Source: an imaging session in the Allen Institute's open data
# Seven cells that listen to their neighbourhood: motor cortex on a day without learning

When one small spot in this patch of mouse motor cortex is made to fire, almost no cell farther than 30 µm away visibly fires with it. Most grow slightly quieter. Seven cells are the exception. On average they answer about three quarters of the stimulated sites within 200 µm, strongly, and about 50 ms later than the stimulated cells. I will call them listeners. They make up under 3% of the active cells and account for 89% of the reliable long-range responses among them. Yet a single neighbour bursting on its own barely moves them. When the mouse is left to behave, the same seven rise and fall together. They act like somatostatin interneurons, although nothing in the recording marks their type.

The session was meant to capture learning. The mouse could earn water by raising the activity of one chosen neuron, and that neuron never improved. For much of the session, noise in its signal was enough to deliver the water. The day therefore shows what this circuit does when rewards often arrive unearned, and how steady its strongest pathways are when nothing is evidently learned.

## The circuit and the experiment

Layer 2/3 of motor cortex is a network of excitatory pyramidal cells interlaced with a minority of inhibitory interneurons. Here it was imaged 170 µm below the surface, 58 times a second, in a ten-month-old female mouse on her 22nd recorded session of the task. Calcium indicators made cells brighten when they fired, and 266 cells showed clear activity.

The light-gated channel ChRmine was placed genetically, along with one indicator, in neurons that had expressed the glutamate transporter VGLUT2, so it should be confined to excitatory cells. The mouse also received a virus that puts a second indicator into neurons of any kind. Interneurons should therefore be visible, yet unable to respond to light directly.

Before and after the task, a laser stimulated 50 cell-sized sites one at a time, for 92 ms each. Of these, 47 gave usable data, with about 14 repeats on each occasion. At 39 sites a target cell clearly fired, typically doubling its brightness. The light was not perfectly selective, since about one in six active cells 10–30 µm away responded too. A site is best thought of as a small group of cells, some probably above or below the imaged plane.

In the 18-minute task, a tone began each of 99 trials. The brightness of one cell, the conditioned neuron, then stepped a water spout toward the mouth, with a delay of about half a second. Thirteen steps within ten seconds completed the approach, and the next lick released the water. Several minutes of rest came before and after.

All measurements below come from this one session. The recorded scale would make cell bodies an implausible 27 µm wide, so distances assume half that scale and are approximate.

## What a few excitatory cells do to their surroundings

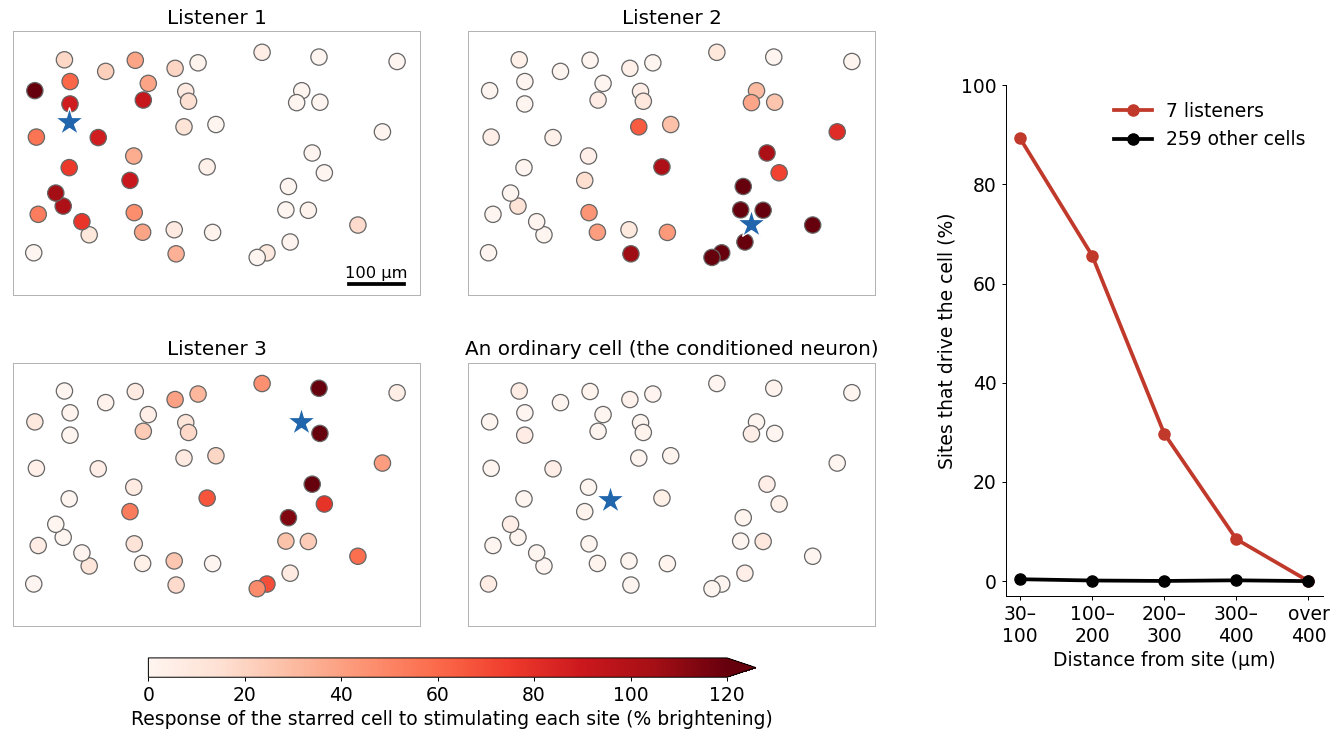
**1. Strong excitation converges on a handful of cells.** Each map shows one cell as a star, with the stimulation sites coloured by how strongly they drove it. Among 12,364 pairings of a site and a cell more than 30 µm apart, 107 gave a reliable increase both before and after the task. Shuffled trials gave 10 to 15. The seven listeners accounted for 95 of the 107, with 9 to 19 sites each. No other active cell had more than three, and 249 had none. The same seven came out on top in each round of stimulation taken separately. A few faint patches, perhaps cells out of focus, behaved similarly, so there may be more.

Listeners answered 89% of sites within 100 µm, 66% at 100–200 µm, 30% at 200–300 µm and none beyond 400 µm. Within 200 µm the overall figure was 73%, ranging from about 40% to 100% between listeners, against 0.2% for all other cells. A typical effective site brightened a listener by about 55% and produced a visible response on two trials in three. Together, the seven heard 41 of the 47 sites.

Listeners have strong signals, but that does not explain their status. The 40 other cells with the cleanest signals answered only 3 of 555 nearby sites. Nor are they one cell seen several times, since the closest two lay about 100 µm apart. The simplest reading is that each pools input from many excitatory cells around it, and that a small group of those firing together is enough to make it fire.

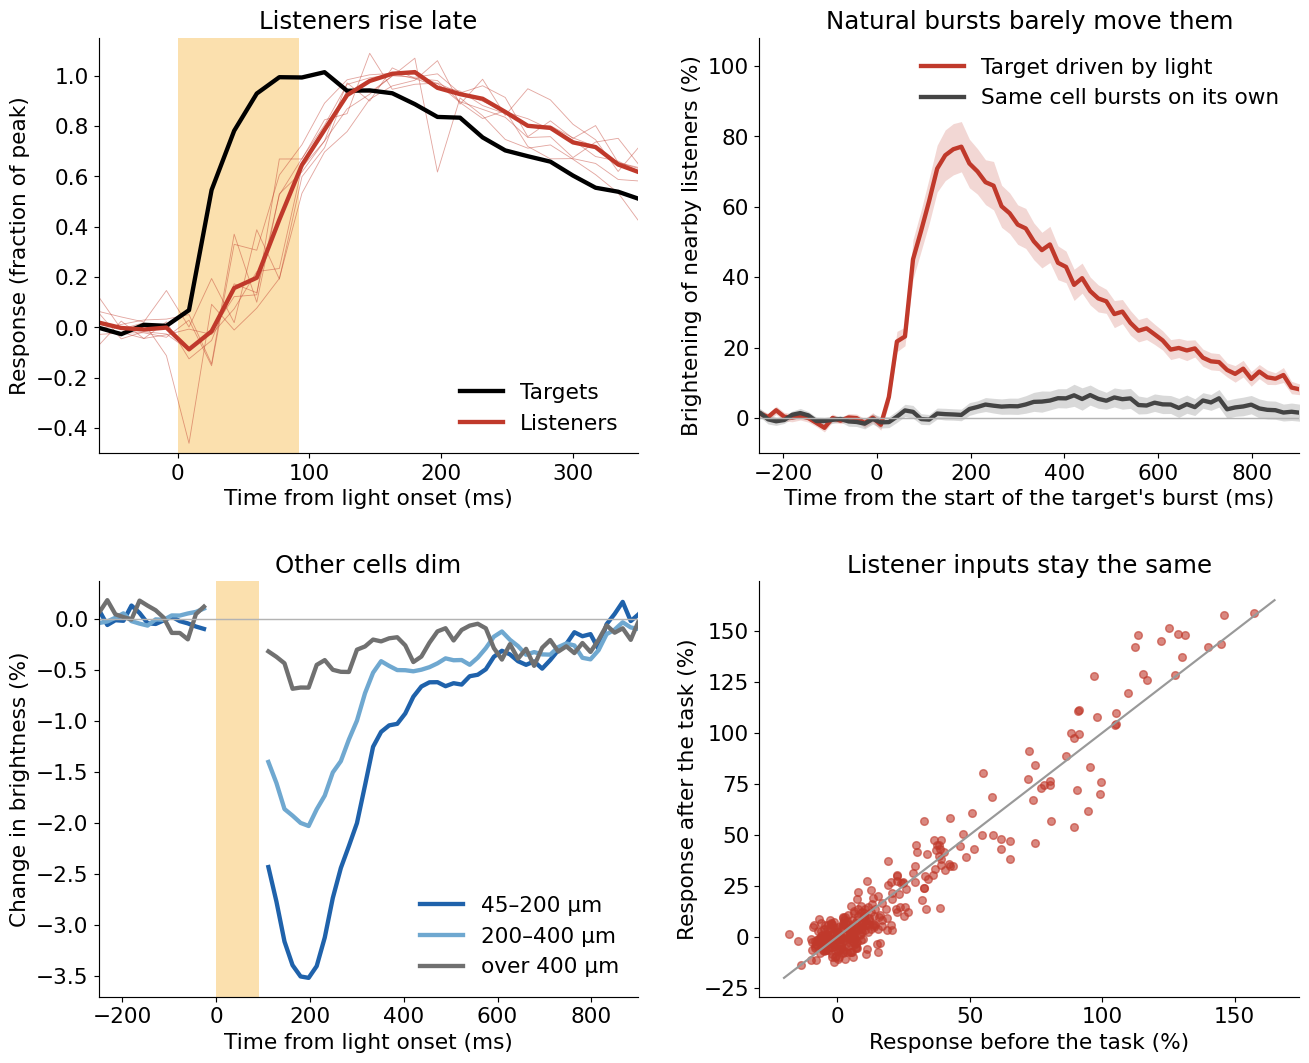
**2. Listeners respond late, as if their input has to build up.** Target cells reached half their peak about 27 ms after the light came on (upper left; the shading marks the light). Listeners took 74–93 ms, with a median of 78 ms, and kept rising after the light ended.

The main rival explanation is that stray light excites the listeners directly. Timing argues against it. Weakly driven targets were still fast, at 22 ms, and so were cells caught at the edge of the beam, at 32 ms. One listener happened to be a target itself, and even under the beam it took 74 ms. That suggests it lacks the channel and was driven by its neighbours, although slower calcium handling or a different mix of indicators could add to the delay. Nearby sites with a clearly firing target also drove listeners harder than sites without one, giving 61% against 26% brightening.

Other work offers a close match. Synapses from pyramidal cells onto somatostatin interneurons start weak and strengthen steeply during a burst, so that a fast train in even one pyramidal cell can recruit the interneuron (Kapfer and colleagues, 2007; Silberberg and Markram, 2007). In slices of mouse somatosensory cortex, these synapses grew about twentyfold by the fifth spike of a fast train, and the resulting inhibition began after about 55 ms (Marchionni and colleagues, 2022). Rarity, dense local input and delay all fit. My guess is that the listeners are such cells.

**3. One cell's natural burst is rarely enough.** Twenty-three target cells near a listener also burst on their own, at rest or in the task. These bursts were nearly as large as the ones the light evoked, at 114% against 134% brightening. Yet listeners within 200 µm brightened by only 3% after a natural burst, against 60% after the light (upper right). The conditioned neuron's bursts did nothing measurable to a listener about 45 µm away.

The stimulation itself points the same way. Sites without a visible target response still drove a listener in 6 of 14 nearby pairings. And from trial to trial, the size of a listener's response barely followed that of the target (correlation 0.05). The light probably fires several cells at once, some unseen, and may pack their spikes more tightly than a natural burst does. Listeners seem to detect such concerted firing, so their responses cannot be counted as single synaptic connections.

**4. The rest of the neighbourhood is briefly suppressed.** Ordinary cells 45–200 µm from a site dimmed by 2.1% on average over the third of a second after the light (lower left). The dip reached about 3.5% near 190 ms and had largely gone by 600 ms. It appeared around 46 of the 47 sites. It weakened to 1.2% at 200–400 µm and 0.4% farther out. Silent cell-sized patches at the nearer distances dimmed by only 0.3%, which points to lost firing and away from an optical effect.

A suppressive surround around single stimulated neurons is known from auditory and parietal cortex (Khoury and colleagues, 2025). Here its reach resembles that of the listeners, and its trough coincides with their peak. It is tempting to conclude that they cause it, but the session does not show that. Sites that drove listeners harder suppressed at most slightly more (rank correlation about 0.1 to 0.3), and differences between sites were mostly noise. Sites without a visible target suppressed just as much. Feedback inhibition remains the likely mechanism, probably shared among many interneurons that were not seen.

**5. The listeners' inputs came through the task unchanged.** The two rounds of stimulation were about half an hour apart, with 79 rewards in between. Across 326 pairings of site and listener, responses before and after correlated at 0.96 (lower right), and at 0.89 with the effect of distance removed. Half of the repeats predicted the other round as well as they predicted the remaining repeats of their own round, at about 0.93 in both cases. Each listener's average response ended between 94% and 116% of its starting value. The surround suppression was also similar in the two rounds.

Each listener thus has a specific pattern of strong and weak inputs, probably set by which axons contact it, and ordinary task activity did not rewrite that pattern. This says little about connections among pyramidal cells, whose individual responses were too small to measure well. The conditioned neuron was not itself stimulated, and no site reliably drove it in either round.

## What the circuit did in the task

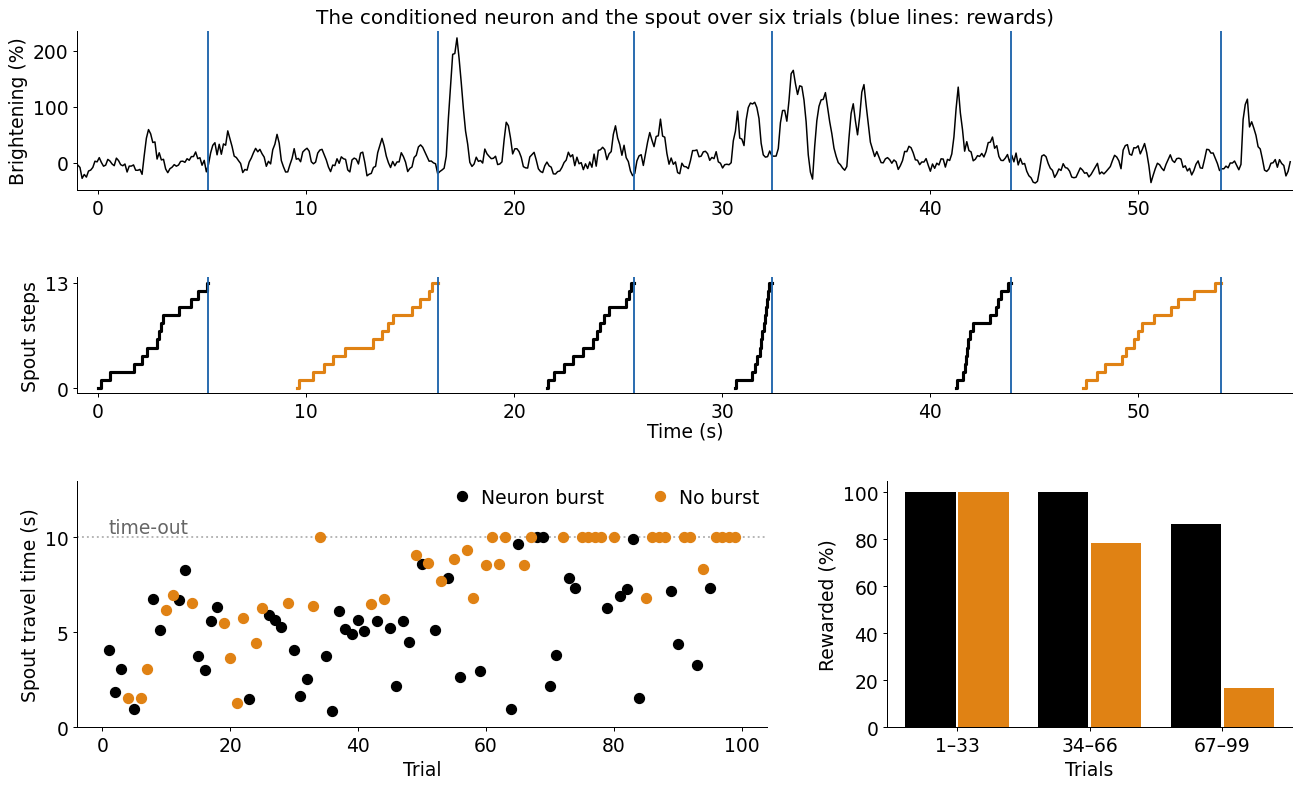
**6. The conditioned neuron was rewarded for little and did not improve.** The neuron did control the spout. Its signal predicted the steps better than any other in the field. During its bursts, meaning calcium events well clear of the noise, the spout made 6.5 steps per second. But the spout also crept forward at 1.5 steps per second between bursts, and this creep supplied 73% of all steps. On 28 of the 79 rewarded trials the neuron produced no burst during the approach (orange). A more lenient definition of a burst still leaves 17 such trials. Small undetected events may have contributed, but the experimenter also noted noise-driven rewards and raised the threshold for moving the spout.

The creep slowed from 2.3 steps per second in the first third of the session to about 1.0 in the last, presumably for that reason. Rewards fell from 33 to 30 to 16 per 33 trials. Nearly all of the loss was on trials without a burst, which paid 14 times out of 14 at first and 3 times out of 18 at the end. Late trials with a burst still paid 13 times out of 15.

The neuron did not rise to the new demand. It burst 4.0 times a minute at rest beforehand, then 8.7, 6.4 and 4.2 times a minute across the thirds of the task. The initial jump was unremarkable, since four cells in five grew more active when the task began. Its mean activity during the approach showed no upward trend, and its change from early to late was in the middle of the population's range. Most cells declined somewhat, perhaps as rewards thinned or the mouse grew less thirsty.

Mice in this task usually raise the conditioned neuron's activity within tens of trials, and local connectivity changes as they do (Daie and colleagues, 2026 preprint). There the threshold sits at the neuron's median resting brightness, so some creep is built in. A plausible reason for the failure here is that the creep alone was enough. Early rewards came whether the neuron burst or not, and by the time bursts mattered the mouse may have been less motivated.

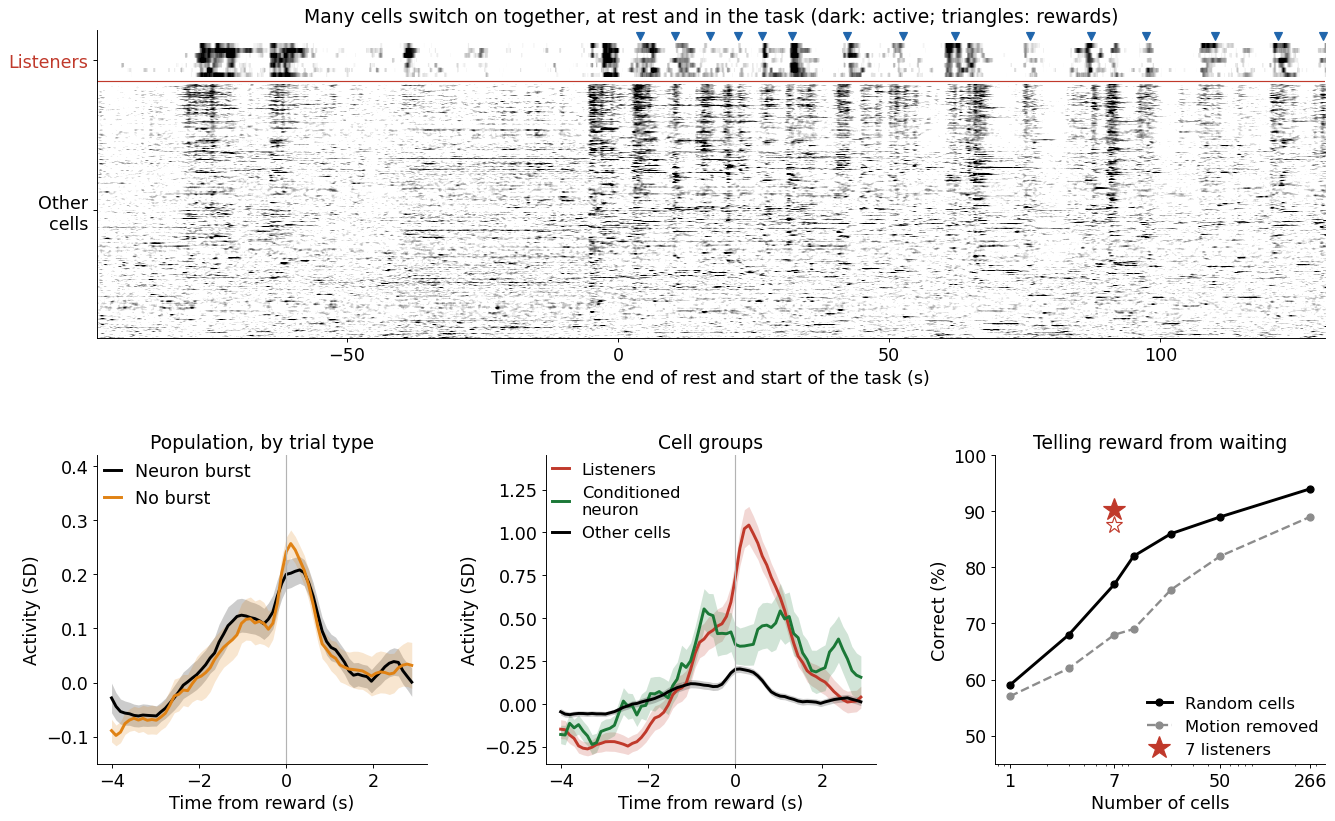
**7. The population rises as the mouse prepares to drink, and the conditioned neuron rises with it.** The starting tone changed the activity of only a handful of the 266 cells. In the last second or so before the spout arrived, however, 110 cells were more active and about 20 less active than earlier on. Around the reward, 132 were more active and 30 less. The cells did not form a long sequence: 116 of those 132 peaked between 0.2 s before the reward and 0.6 s after it, while the mouse licked.

The build-up could be mistaken for the effort that moves the spout. Yet it was nearly as large when the conditioned neuron did not burst and the spout simply drifted in (lower left). It measured 0.13 against 0.17 standard deviations (SD) of a cell's activity. Activity rose once the spout had made about eight of its thirteen steps, and elapsed time explained little more. The likely cause is that the mouse senses the spout coming and starts reaching for it. On 33 of the 79 rewarded trials she was licking before its last step, and the build-up was then about twice as large.

Movement could also distort the signals. The tissue seemed to shift around each reward, as small bright specks changed in brightness together. Discounting what varied with those specks reduced the approach cells from 110 to 40 and the reward cells from 132 to 79, or to about half that on stricter assumptions. It also left the build-up on trials without a burst indistinguishable from zero. Such discounting also removes real activity tied to movement, so the true counts are uncertain.

The cells recruited in the task were largely those that already switched on together at rest, in bouts of a few seconds (top panel). One shared pattern carried 12% of the variation in activity, against 1% by chance, and cells took part in it to a similar degree at rest and in the task (correlation 0.77). At rest, the conditioned neuron was bursting 31% of the time when this pattern was strong and 3% of the time otherwise. In the task it burst 2.9 times a minute while the spout was far away, 8.0 times when it was near, and 11.7 times in the three seconds after reward. Half of its burst activity fell in those three seconds, which made up 22% of the task and could earn nothing. It behaved like an ordinary member of a group driven by movement or arousal.

**8. The listeners act as one group and report the reward moment well.** They were identified by stimulation alone, so their behaviour in the task is an independent test of whether they form a class. Pairs of listeners correlated at 0.54 during the task and 0.65 at rest. The average pair of cells in the task correlated at 0.06, and pairs among the 40 cleanest other cells at 0.15. Listeners more than 400 µm apart still correlated at 0.45. Their coupling stayed at 0.50 after discounting tissue motion and the population average, so they share something beyond the general level of activity.

All seven were activated around reward, peaking about 0.3 s after it (lower middle). They ranked within the top 48 of the 266 cells and included the strongest two.

On held-out trials, the seven listeners distinguished the reward moment from early waiting 90% of the time, where chance is 50% (lower right). One random cell managed 59%, seven managed 77%, and about fifty were needed to match the listeners. The seven best of the other cells did about as well, at 88%, and all 266 reached 94%. Tissue motion alone gave 82%, so the readout probably reflects the act of drinking as much as the reward. With motion discounted, however, the listeners kept 88% (open star) while seven random cells fell to 68%.

Pooling would explain much of this, because a cell that sums many noisy neighbours carries a cleaner version of what they share. Indeed, discounting everything that the other cells predict cut the listeners' coupling to about 0.2. The remainder could come from unseen neighbours or another common input, perhaps a neuromodulator, though that is a guess. Somatostatin cells are also known to be highly coordinated with one another.

## What this adds up to

In this patch of cortex, a burst forced on a few excitatory cells at once rarely spreads visibly to other ordinary cells. It reliably recruits a small, tightly coordinated set of cells, and it is followed by a few hundred milliseconds of mild suppression over a few hundred micrometres. The same small set is among the most strongly engaged when the mouse drinks, and its inputs were stable across a task in which the conditioned neuron did not improve.

If the listeners are inhibitory, they would act as a delayed brake on groups of neighbours that fire together, while letting a lone cell's bursts pass. Whether successful learning adjusts that brake is a question for sessions in which the neuron does improve. This one shows how little the listeners' inputs change when it does not.

